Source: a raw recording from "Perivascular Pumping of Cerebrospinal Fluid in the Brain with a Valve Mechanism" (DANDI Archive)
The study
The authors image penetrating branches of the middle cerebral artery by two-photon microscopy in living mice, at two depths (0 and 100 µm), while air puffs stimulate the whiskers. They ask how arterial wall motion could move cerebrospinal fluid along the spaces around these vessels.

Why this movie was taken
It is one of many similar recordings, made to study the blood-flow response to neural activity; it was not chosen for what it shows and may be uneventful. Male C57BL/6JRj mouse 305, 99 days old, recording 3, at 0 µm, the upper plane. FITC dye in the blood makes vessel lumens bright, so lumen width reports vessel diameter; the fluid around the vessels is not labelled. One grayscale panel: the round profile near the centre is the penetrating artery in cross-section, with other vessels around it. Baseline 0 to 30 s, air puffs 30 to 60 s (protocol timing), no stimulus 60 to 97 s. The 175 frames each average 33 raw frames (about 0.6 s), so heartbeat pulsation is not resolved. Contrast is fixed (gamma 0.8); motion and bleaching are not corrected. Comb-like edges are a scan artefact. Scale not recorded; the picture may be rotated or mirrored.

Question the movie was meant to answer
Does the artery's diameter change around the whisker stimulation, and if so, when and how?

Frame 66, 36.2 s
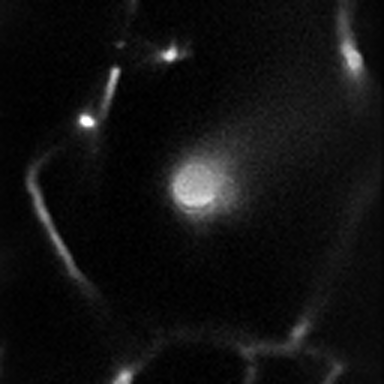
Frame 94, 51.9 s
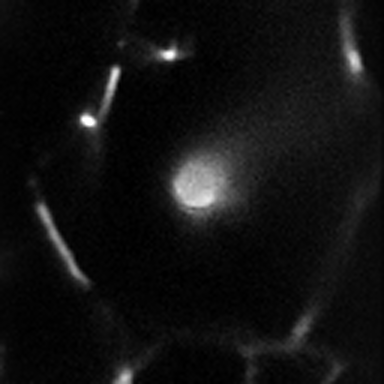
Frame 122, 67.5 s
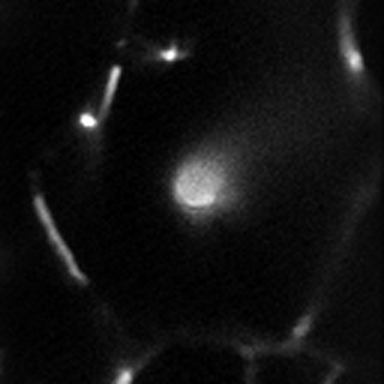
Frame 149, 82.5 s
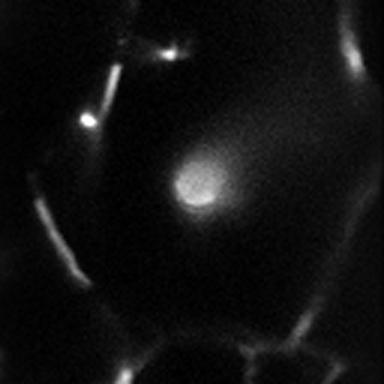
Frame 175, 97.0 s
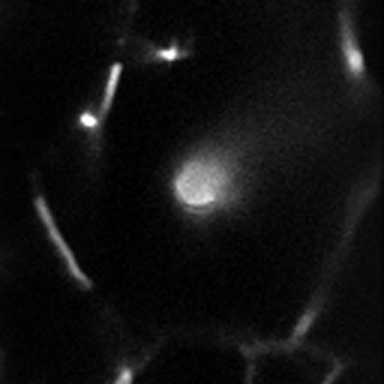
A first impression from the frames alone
One capillary stays stalled for at least 45 s while its neighbours keep their plasma signal. Seen: from about 52 s to the end, the bend stays almost dark and a bright plasma column next to it keeps a sharp end. The kymograph turns from a filled, flickering band into fixed faint bands at this moment. The branches beyond the artery keep their signal. Established: red and white cells exclude FITC, and flowing cells would blur such boundaries in 0.6 s averages. Earlier notes cite most stalls in other mice as under 8 s, so this one is long. Inference: red cells, perhaps behind a white cell, are packed at the bend. The stall begins during the puffs, but one trial cannot link it to them. Its true length is unknown because the movie ends first.

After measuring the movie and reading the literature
Blocked capillary's contents slide, then slip back
In one living mouse, one small brain vessel seemed to stop carrying cells through for the last 45 seconds of the recording, and partway through its trapped blood slid a short way along the vessel and back while the tissue beside it barely moved.

The tests that would settle this, raw 59 Hz frames and a z-stack, could not be run. Within the averaged movie, 1 capillary in 1 of 6 movies appears to stop passing cells for at least 45 s. From 53 s its pattern repeats from frame to frame with correlation 0.95-0.99, against 0.53-0.64 in erratic stretches between 28 and 47 s. The bend falls from 54 to about 8 while a plasma column beside it stays bright. Five of 6 neighbouring regions keep or gain signal; the sixth fell near 27 s. Notches along the column stay in place, which argues against drift and loss of focus, though slow focus change elsewhere is possible. Averaging blurs moving cells, so it would not create a lasting sharp edge, but it can hide a brief passage.

Two parts of the first reading change. First, the capillary was not simply flowing and then stopped. At 5-26 s it held 84-90% of static-plasma brightness, so few red cells. Cells crossed erratically from about 28 s, just before the nominal puffs, and it paused at 34.6-35.7 and 39.0-43.5 s. A held dark gap in a bottom branch ended near 27 s; a link is untested. The same vessel showed brief holds in recording 1, 6 of 7 outside the puffs. Stimulation is therefore not needed to explain stalling here, and one trial cannot test it. The artery was about 4% below baseline when the long stall began.

Second, the trapped contents were not motionless. Between 73.6 and 80.8 s the column's upstream edge shifted about 15-20 path pixels and returned within one frame step. The downstream edge moved the same way by about 9, and the column measured 88-93 px in peak frames against medians of 97-101. It is therefore not shown to move as a rigid unit; the far end lies where the vessel leaves focus. A yielding or out-of-view obstruction, or loss of driving pressure, fits better than a cell firmly stuck in view, but none is tested. Correlations with other vessels come mainly from this one excursion.

The nearest paper opened, PMC10495839, already shows short and long stalls by the same line-versus-time test, with most under 8 s; others note stalls lasting minutes. What is left is the shift and return, not found in the passages read. The source paper could not be opened; its record concerns arteries. Four other movies offer few suitable capillaries, so absence there is weak.

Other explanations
1. Bend left focus at 52 s: about 0.04. For: the rod brightened and the artery's apparent area fell, so slow focus change is possible. Against: fixed notches, near-constant spot, edges that slide and return.
2. Continuing flow with a standing pattern: about 0.03. Against: sharp edges sliding and returning.
3. White-cell or platelet plug outside the view, or one that yields: about 0.45. PMC10495839 suggests adherent neutrophils for longer stalls. No label here.
4. Near-zero pressure difference, no plug: about 0.25. For: reversible slide. Against: only one large excursion; no independent pressure signal; the association with other vessels mostly vanishes without it (bottom right -0.44 to -0.16, top right 0.38 to 0.26).
5. Adherent cell within view: about 0.2.
6. Whisker stimulation as trigger (a separate question): about 0.1. Artery area peaked near +8% at 36-38 s and was about 0.96 of baseline at onset. Erratic cells began near 28 s, before nominal puff onset. One trial.

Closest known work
Nearest: PMC10495839 (opened in part): two-photon stalls in mouse cortex; same line-versus-time correlation test, stationary shadows, short and long events, repeated stalling in a subset of capillaries, most events <8 s. It covers the stall. Left over: the trapped column shifting and returning, not described in the passages read.
PMC12340613 (opened in part): stalls can last minutes and recur in the same capillaries; oxygen measured.
PMC13681361 (opened in part): review; stalls last seconds to minutes or longer, including intermittent and persistent forms, with normal flow in adjacent capillaries.
PMC11936728 (opened in part): stalls usually reperfuse in one or two 8.5 s volumes, some longer.
PMC8962364 (opened in part): stalls after pericyte loss; no column motion in passages read.

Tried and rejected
Against my reading: the two column ends moved by unequal amounts and the column measured 88-93 px in peak frames, so 'rigid unit' is withdrawn; the downstream end lies where the vessel leaves focus, which may bias that edge. The 100 px notch weakened from -23 to -16 during the slide. Small local shifts in the artery and top-right regions occur at the same time, about 0.4-0.8 px in medians. Column position against artery area r -0.36, raw; artery brightness r 0.25, p 0.28. The episode finder flagged nearly uniform stretches at 0.6-23 s, not counted, and split the long stall at 80.3-80.8 and 93.1-93.7 s, although whole-segment correlation stayed at or above 0.956 after 82 s. A bottom-branch window was misread in the first draft and is corrected above. A guessed paper id opened an unrelated paper and was discarded.

